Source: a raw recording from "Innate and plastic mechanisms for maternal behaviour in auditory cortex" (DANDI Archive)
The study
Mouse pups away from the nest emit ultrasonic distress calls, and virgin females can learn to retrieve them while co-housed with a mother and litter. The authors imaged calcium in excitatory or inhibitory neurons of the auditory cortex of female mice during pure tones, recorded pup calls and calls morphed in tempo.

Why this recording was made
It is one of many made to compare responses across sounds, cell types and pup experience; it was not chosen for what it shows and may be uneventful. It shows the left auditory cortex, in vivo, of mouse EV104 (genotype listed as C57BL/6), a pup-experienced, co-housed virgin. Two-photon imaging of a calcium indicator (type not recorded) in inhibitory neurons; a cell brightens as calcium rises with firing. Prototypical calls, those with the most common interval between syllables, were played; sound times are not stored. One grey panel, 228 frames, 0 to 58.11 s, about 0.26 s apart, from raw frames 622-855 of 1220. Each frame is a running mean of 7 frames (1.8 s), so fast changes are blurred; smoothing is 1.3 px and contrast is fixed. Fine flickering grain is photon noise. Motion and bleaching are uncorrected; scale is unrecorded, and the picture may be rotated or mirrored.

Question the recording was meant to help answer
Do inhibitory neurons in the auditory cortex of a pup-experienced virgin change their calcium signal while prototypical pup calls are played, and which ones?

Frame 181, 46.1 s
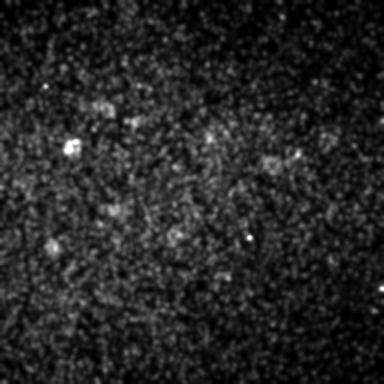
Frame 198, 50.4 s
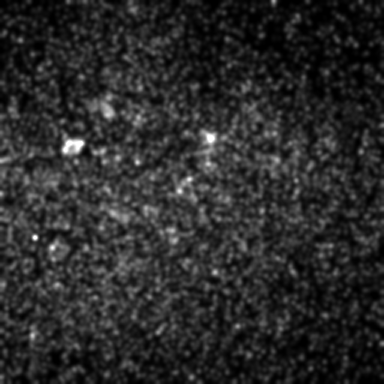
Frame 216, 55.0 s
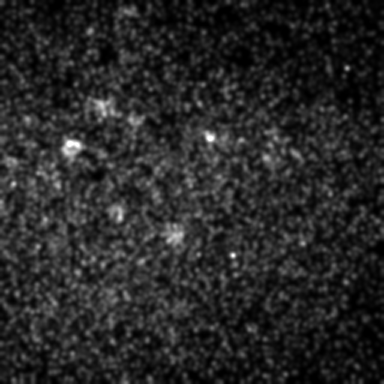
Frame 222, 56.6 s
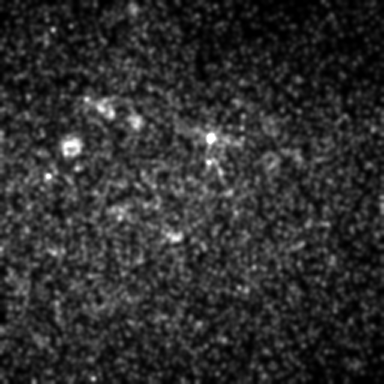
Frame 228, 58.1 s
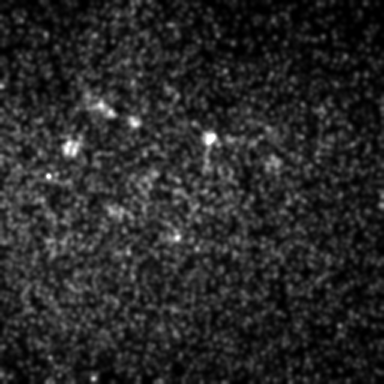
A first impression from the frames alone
A small labelled body brightens in two steps over about 8 s without returning to rest, together with its branches. Seen: the body jumps near 50.2 s, loses about a third of its signal by 55 s, then climbs from 55.5 s to its highest level of the movie. A strand below it and side bands appear near the two rises. The sideways shift is negligible and the brightest neuron does not follow. Established: calcium clears over roughly a second after firing stops, so a signal held for several seconds implies continued or repeated entry. Inference: one inhibitory cell may build up firing in its soma and dendrites together. Because it is smaller than the brightest neuron's soma, it may instead be a dendritic trunk or branch point. A slow change in depth remains a rival.

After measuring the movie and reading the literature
One small inhibitory cell brightens late in clip
A small, normally dim labelled body in a mouse's auditory cortex roughly doubled in brightness for the last eight seconds of a clip, probably because one inhibitory cell was active, as other cells in these recordings often are.

Two things limit any conclusion: depth was not recorded and sound times are missing. What is seen is one body and one episode.

The body is a dim spot for 49 s, at 39.5 +/- 11.9 units. It then rises to about 100 and stays well above its earlier mean to the end. No other place changes by more than 41% as much. It does not slide sideways, and the brightest neuron does not follow.

The two-step shape is likely but less secure than first described. Between 47% and 67% of the body's core is clipped at its peaks, and the dip in the core is within its ordinary fluctuations. The less clipped rim does dip clearly, from 42 to 21 and back to 44. The claim of a highest-ever second peak cannot be kept. The averaging matters too: the vivid spot on the strand lasts exactly seven frames and is one bright raw frame spread by the running mean. Weaker strand signal stays mostly within its earlier range. A right-hand band rises only in the second step and a lower-left process only in the first, so a joint brightening of body and branches is only partly supported.

Could depth explain it? Some results favour that: the field brightens at both rises, one other cell also reaches a new maximum in the second, and the strand brightened as much during an apparent depth excursion at 3 s. Against it, earlier frames with matching cell and background brightness never show the body so bright (10, 32 and 4 overlapping frames), and the other cells are dim in one rise and bright in the other. A local or new displacement remains possible, at about 18%.

Activity in one inhibitory neuron is the better account, at about 75%. In EV31 a complete neuron with branches brightens twice while its neighbour is steady. All five other movies contain cells held bright for at least 3 s, and 10 of 158 candidate cells show two peaks without full return, 5 of them in the naive mouse; this count misses the present body, so it is no rate. Sustained fluorescence following continued firing is established for cortical interneurons, although the indicator here is unrecorded. 'Builds up' is too strong.

No link to calls or pup experience is claimed. The source paper could not be opened, and its record reports no such event. Verdict: a real brightening of one body, probably ordinary activity, with its branches only partly shown.

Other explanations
1. Change in depth, global or local (about 18%). For: field brightening at both rises; mean of six cells 0.85 in the first step; c3 brightens in the second; depth-like excursions at about 3 and 32 s, and the strand at 3 s reaches 32, its first-step value. Against: the body did not leave its range in those excursions, and the matched-state test found no earlier body value as high in 10, 32 and 4 frames; cells are dimmer in the first step (0.85) but brighter in the second (1.16). A local or novel displacement is not excluded. The regression test failed its own control (r = 0.19) and counts for neither side.
2. Single raw-frame event spread by the 7-frame mean: accounts for the bright strand spot (1 of 1 checked) but not the body, raised for 32 frames.
3. Display clipping: can flatten peaks, hide or shrink the dip and enlarge the area; cannot create the rise.
4. Local dendritic event without somatic firing (about 5%): not testable here, since the body may be a trunk.
5. Shared drive such as arousal or sound activating this cell, c3 and background: compatible with the best explanation; untested.

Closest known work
PMC6664352 (opened, passages): nearest paper opened. Review of in vivo calcium signals; calcium in cortical GABAergic somata correlates with firing rate and signals of successive spikes overlap. Same: sustained interneuron fluorescence is expected from continued firing. Differs: electrode-calibrated, visual cortex, no pup calls. Left as new: nothing beyond one further uncalibrated example.
PMC8387235 (opened, passages): related work on co-housed virgins; auditory cortex by photometry and single units. Passages read show no single-interneuron imaging.
PMC9640570 (abstract opening only): dendritic calcium spikes in hippocampal PV interneurons of awake mice; different region and trigger.
PMC6974354 (abstract opening only): coupled soma and dendrite calcium in layer 5 excitatory cells.
PMC7318612 (abstract opening only): correction of z-motion artefacts, the main rival.

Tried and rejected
Spatial null and masked shift estimate; saturation, centroid, area, and correlations in frames 1-190: body with background r = -0.01, with cells r = 0.01, with strand r = 0.29; strand with background r = 0.27. Regression on other cells, background and shift: no skill and control failed, rejected. Raw-frame reconstruction from the running mean exposed the one-frame strand spot; first body rise comes mostly from two raw-frame differences (200 and 134, SD 44), so onset is nearer 51 s than 50.2 s, though clipping limits this. Dip test, matched-state test and every-cell z-scores. Automated count in six movies: misses the body, so used only for existence in other movies. A check failed and was rerun as a check.

